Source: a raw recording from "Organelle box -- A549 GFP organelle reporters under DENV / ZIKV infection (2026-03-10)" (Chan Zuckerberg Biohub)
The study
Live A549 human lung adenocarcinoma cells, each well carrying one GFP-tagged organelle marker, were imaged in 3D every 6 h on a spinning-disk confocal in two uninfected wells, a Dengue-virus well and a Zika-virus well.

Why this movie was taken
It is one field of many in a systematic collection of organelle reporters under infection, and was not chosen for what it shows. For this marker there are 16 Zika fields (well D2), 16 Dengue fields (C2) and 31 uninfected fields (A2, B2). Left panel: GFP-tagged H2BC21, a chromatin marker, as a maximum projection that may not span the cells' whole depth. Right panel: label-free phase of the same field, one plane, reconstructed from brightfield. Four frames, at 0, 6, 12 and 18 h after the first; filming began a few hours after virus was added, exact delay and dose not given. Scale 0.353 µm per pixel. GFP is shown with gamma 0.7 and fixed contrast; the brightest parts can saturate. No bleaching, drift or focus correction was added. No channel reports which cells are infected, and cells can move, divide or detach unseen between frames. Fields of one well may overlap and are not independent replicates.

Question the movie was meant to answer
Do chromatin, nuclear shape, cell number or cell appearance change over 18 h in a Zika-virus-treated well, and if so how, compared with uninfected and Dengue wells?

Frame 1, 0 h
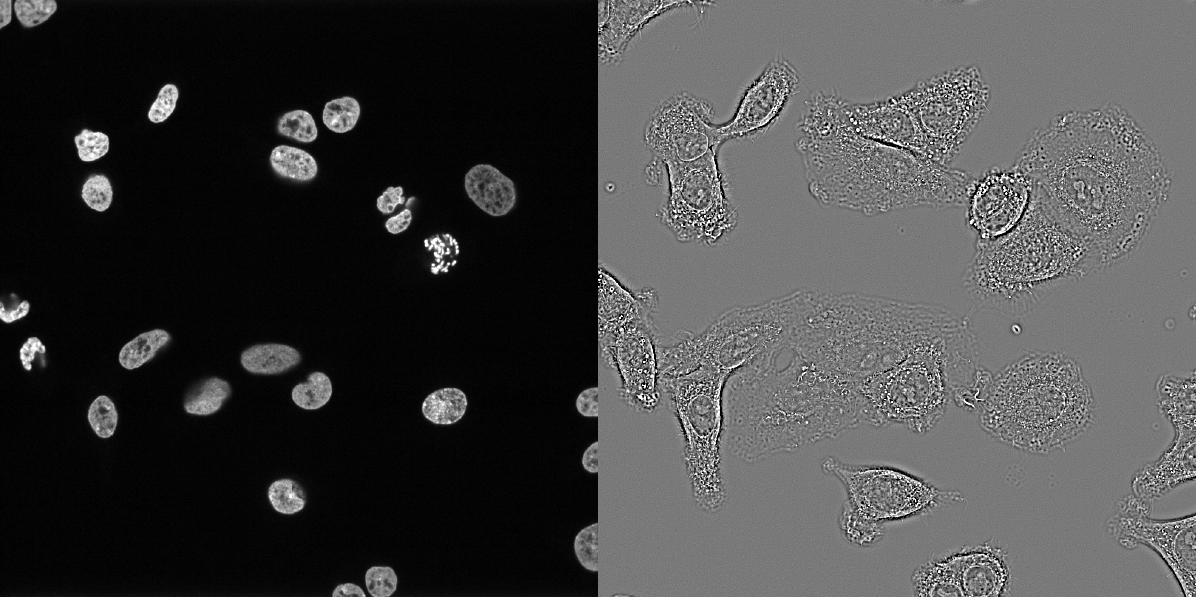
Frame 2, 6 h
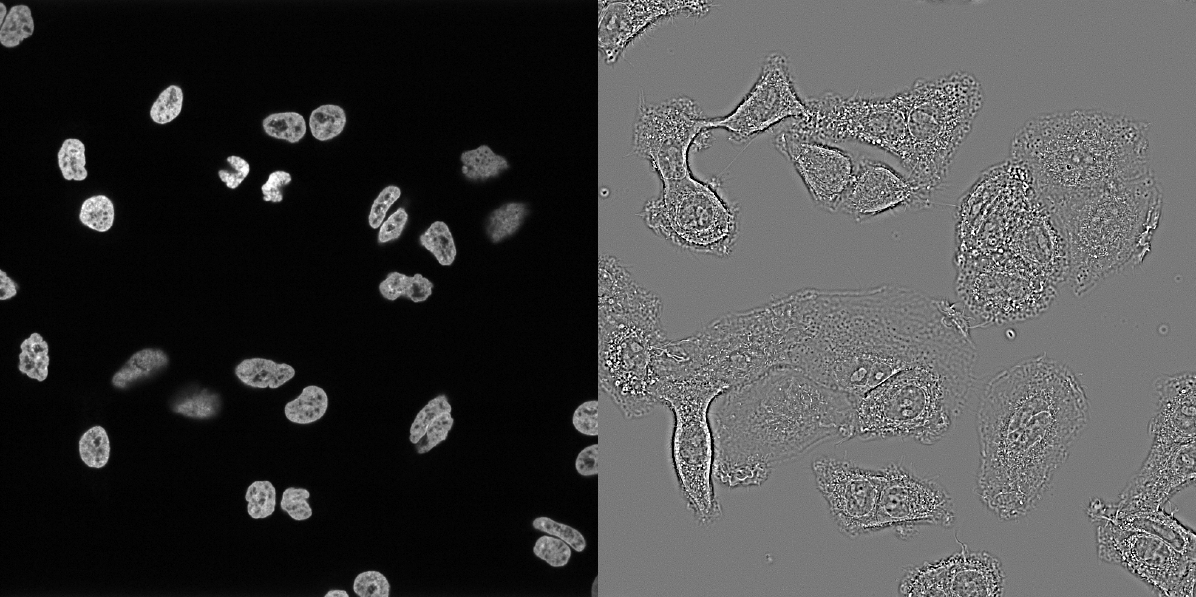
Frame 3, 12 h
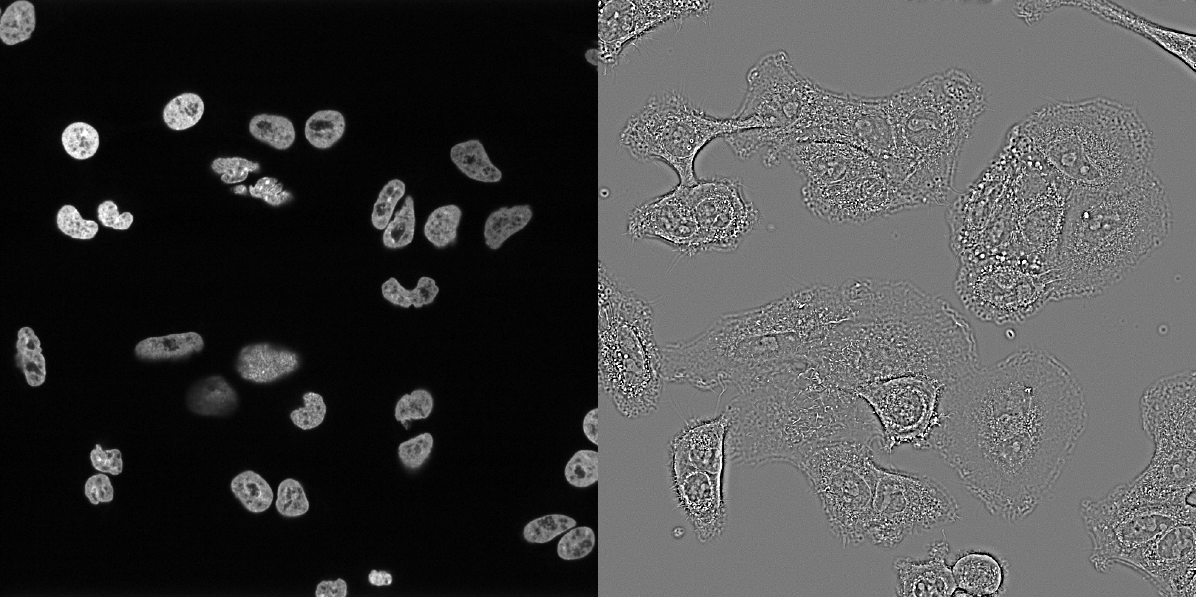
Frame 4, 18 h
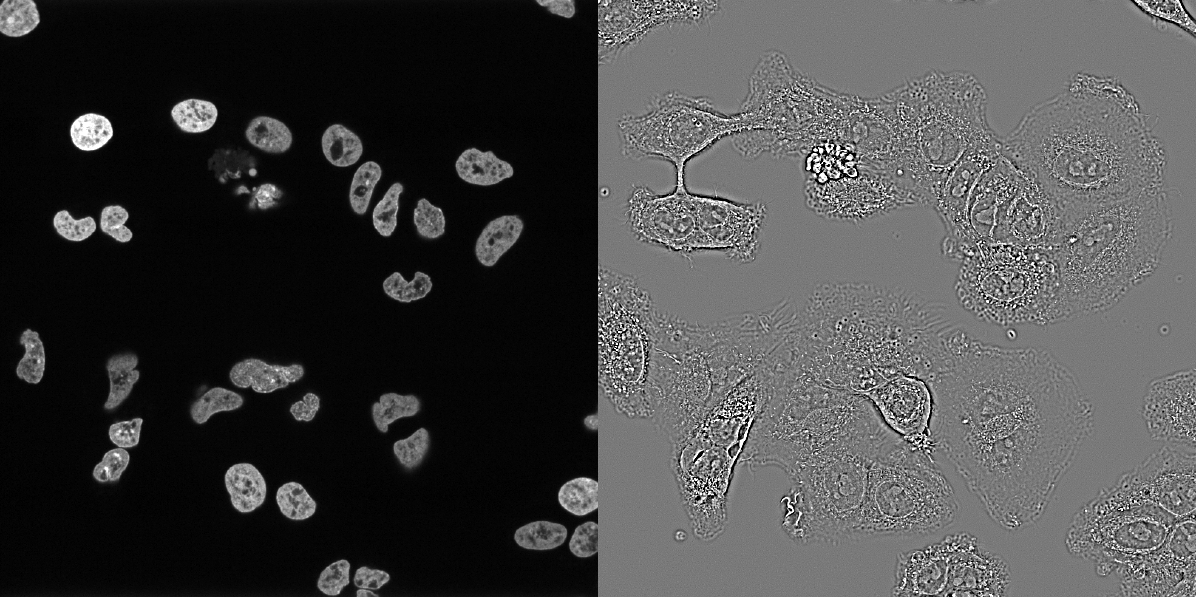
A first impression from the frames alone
Probable sisters degenerate in different ways: one loses its H2B signal with dim histone spread through the blebbing cell, the other clumps. Seen: one smooth nucleus at 0 h is replaced by two compact curved nuclei at 6 h. These decondense but stay furrowed, with a small body between them, at 12 h. At 18 h one is a faint, wide patch with round holes and a bright round body, lying under the cluster of blebs, while the other is a bright ragged clump in a cell that is still spread. Inference: the holes in the dim patch may be blebs or vacuoles excluding H2B-GFP, so some histone may have left chromatin and entered the cell body. Classical apoptosis usually leaves bright compacted fragments, so such extensive signal loss raises secondary necrosis, lytic death or histone release. The small body between the pair at 12 h suggests a segregation error came first. The paired deaths could reflect a faulty mitosis, inherited damage or infection of both cells; nothing here separates these.

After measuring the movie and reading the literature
Dying cell's tagged histone spreads through its blebs
In one pair of probable daughter cells in a Zika-treated well, one had become a cluster of blebs by 18 h with its tagged histone spread dimly across them, while the other kept a bright clumped nucleus in a flat cell; this most likely shows a familiar form of cell death, but no test here identifies the type or ties it to the virus.

What cannot be tested comes first: there is no caspase, membrane, DNA or infection channel, and 6 h gaps hide the order of events. The way the cell died and its cause are therefore inferred. The projection could also have exaggerated the signal loss, because a maximum projection under-reports diffuse signal and may not reach the top of a rounded cell. It could not easily create dim GFP across that cell.

What is seen is one pair of cells. A smooth nucleus at 0 h is replaced at 6 h by two compact notched nuclei of almost equal total GFP (388k and 393k) in touching cells, which fits a division. At 12 h both are furrowed, with a small chromatin body between them. At 18 h they differ. The upper cell is a cluster of blebs holding 26% of its 12 h projected signal: a dim patch, one bright round body and some fragments. The lower cell is flat, with a ragged bright clump and 68% of its signal.

Against 32 automatically linked nuclei in five movies, whose ratios ran from 0.51 to 2.03, the upper cell is an outlier and the lower is not. The lower cell's degeneration thus rests on shape alone.

The dim patch follows the outline of the bleb cluster (77-94% of it lies inside), so it is GFP spread over a blebbed cell. I could not show whether single blebs hold or exclude it: the correlation with phase is at the edge of chance in the dim part and absent in ZIKV_3. The suggestion that a segregation error came first is weak, since other notched nuclear pairs in this field still have nuclei at 18 h.

A second bleb cluster with dim GFP appears in ZIKV_3. That makes 2 of 6 fields, both from the single Zika well, with 0 of 2 uninfected and 0 of 1 Dengue, whose last frame is too dim to test. The contrast between sisters appears in 0 of 5 other movies. No virus effect follows.

The best reading is apoptosis-like death of the upper cell, at about 70%, with its probable sister at another stage or merely misshapen. Lytic death remains at about 20%. The nearest work I opened filmed division followed by death in Zika-infected neural progenitors carrying a histone reporter (PMC5180086). Histone reaching the cytosol in apoptosis is described in PMC7184752, and nucleosome release in PMC4649531. What is left as new is one picture of H2B-GFP across a blebbed A549 cell beside a differently shaped sister. It is an example of a known kind. Full stacks at 5-10 min with caspase and membrane dyes would settle the route.

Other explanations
1. Secondary necrosis or lytic death of the upper cell (about 20%). For: large drop in signal. Against: GFP remains within a sharp cell outline and compact fragments persist. Can follow apoptosis. Untested without a membrane dye.

2. Caspase-dependent nucleosome release as a distinct route (about 10%, may overlap with the above). For: tagged histone is outside the nucleus; similar location of DNA in PMC4649531. Against: no DNA channel, no GFP seen outside the cell.

3. Projection or depth explains much of the apparent loss (about 40% for the size of the loss; it cannot make the dim GFP across the blebs). For: a rounded cell may rise above the archive's stack, and a maximum projection under-reports diffuse signal. Not testable here.

4. Autofluorescence of a dying cell (about 10%). For: weak, fairly even. Against: it appears as the nucleus is lost and grades into bright fragments. No GFP-free control.

5. Soluble H2B-GFP unrelated to death: a dividing cell in ZIKV_3 at 18 h also shows faint GFP in its cell body, so faint non-nuclear signal alone does not mean death. In the main cell blebbing and fragments argue for death.

6. Zika-specific effect: cannot tell. 2 of 3 Zika fields against 0 of 3 others, from one well, is not evidence.

7. Bleaching or display change: unlikely (under 3%); other linked nuclei in the frame do not fall to 0.26.

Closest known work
Nearest, PMC5180086 (opened at passages): Zika-infected neural progenitors with H2b-mCherry, filmed live; lagging chromosomes, micronuclei, death of progeny; the Figure 6D caption reads 'bipolar cell division followed by death in interphase'. Same: histone reporter, Zika, division then death. Differs: cell type, mock-controlled counts. Left as new: only dim H2B-GFP across a blebbed A549 cell beside a differently shaped probable sister, in one pair; the passages read do not mention that.

PMC7184752 (opened at passages): review; histone H1 and other nuclear proteins reach the cytosol after apoptotic stimuli in mouse fibroblasts. Differs: linker histone, drugs.

PMC4649531 (opened at passages): caspase-dependent HeLa death with nucleosome release and DNA in the cytoplasm. Differs: starvation or staurosporine, extracellular release.

PMC7349056 (opened at passages): Zika-infected A549; shrinkage and blebbing at 4 days, caspase activity higher without RIG-I; wild-type confluency unaffected over 6 days at low dose. Differs: later, no histone reporter. It speaks against assuming early Zika killing here.

PMC4461398 (opened at one passage): death times correlate in newly born sisters and then de-correlate. Differs: TRAIL.

PMC8508646 (opened at passages): review; nuclear bubbles discharging content, DNA moved into apoptotic bodies.

PMC2713420 (opened at passages): protein mobility in apoptotic nuclei; no direct match.

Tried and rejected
Went against my reading or weakened it:
- Lower cell's 68% retention lies within the range of 32 linked nuclei (0.51-2.03).
- GFP-phase correlation in the dim part is 0.14 at the null's 97.5% point; 0.03 in ZIKV_3. The earlier statement that blebs are brighter in GFP is withdrawn.
- Other notched pairs in the field persist to 18 h, so furrowing does not predict death.
- A dividing ZIKV_3 cell shows faint non-nuclear GFP.
- The DENV_3 compact cells at 0 h, which I called dead-looking, are rounded and may be dividing; withdrawn as evidence of death without Zika.
- The bleb-texture score is 0.55 for the main cell, but ZIKV_3 (0.37) overlaps uninfected (up to 0.35), so it does not separate groups.

Checked and cleared: the uninfected1_7 site with +7 grey at 12 h is a small chromatin body and out-of-focus light, not a bleb cluster.

Rejected: bleaching; saturation (2 px); the dim-patch detector, too unspecific, not used.

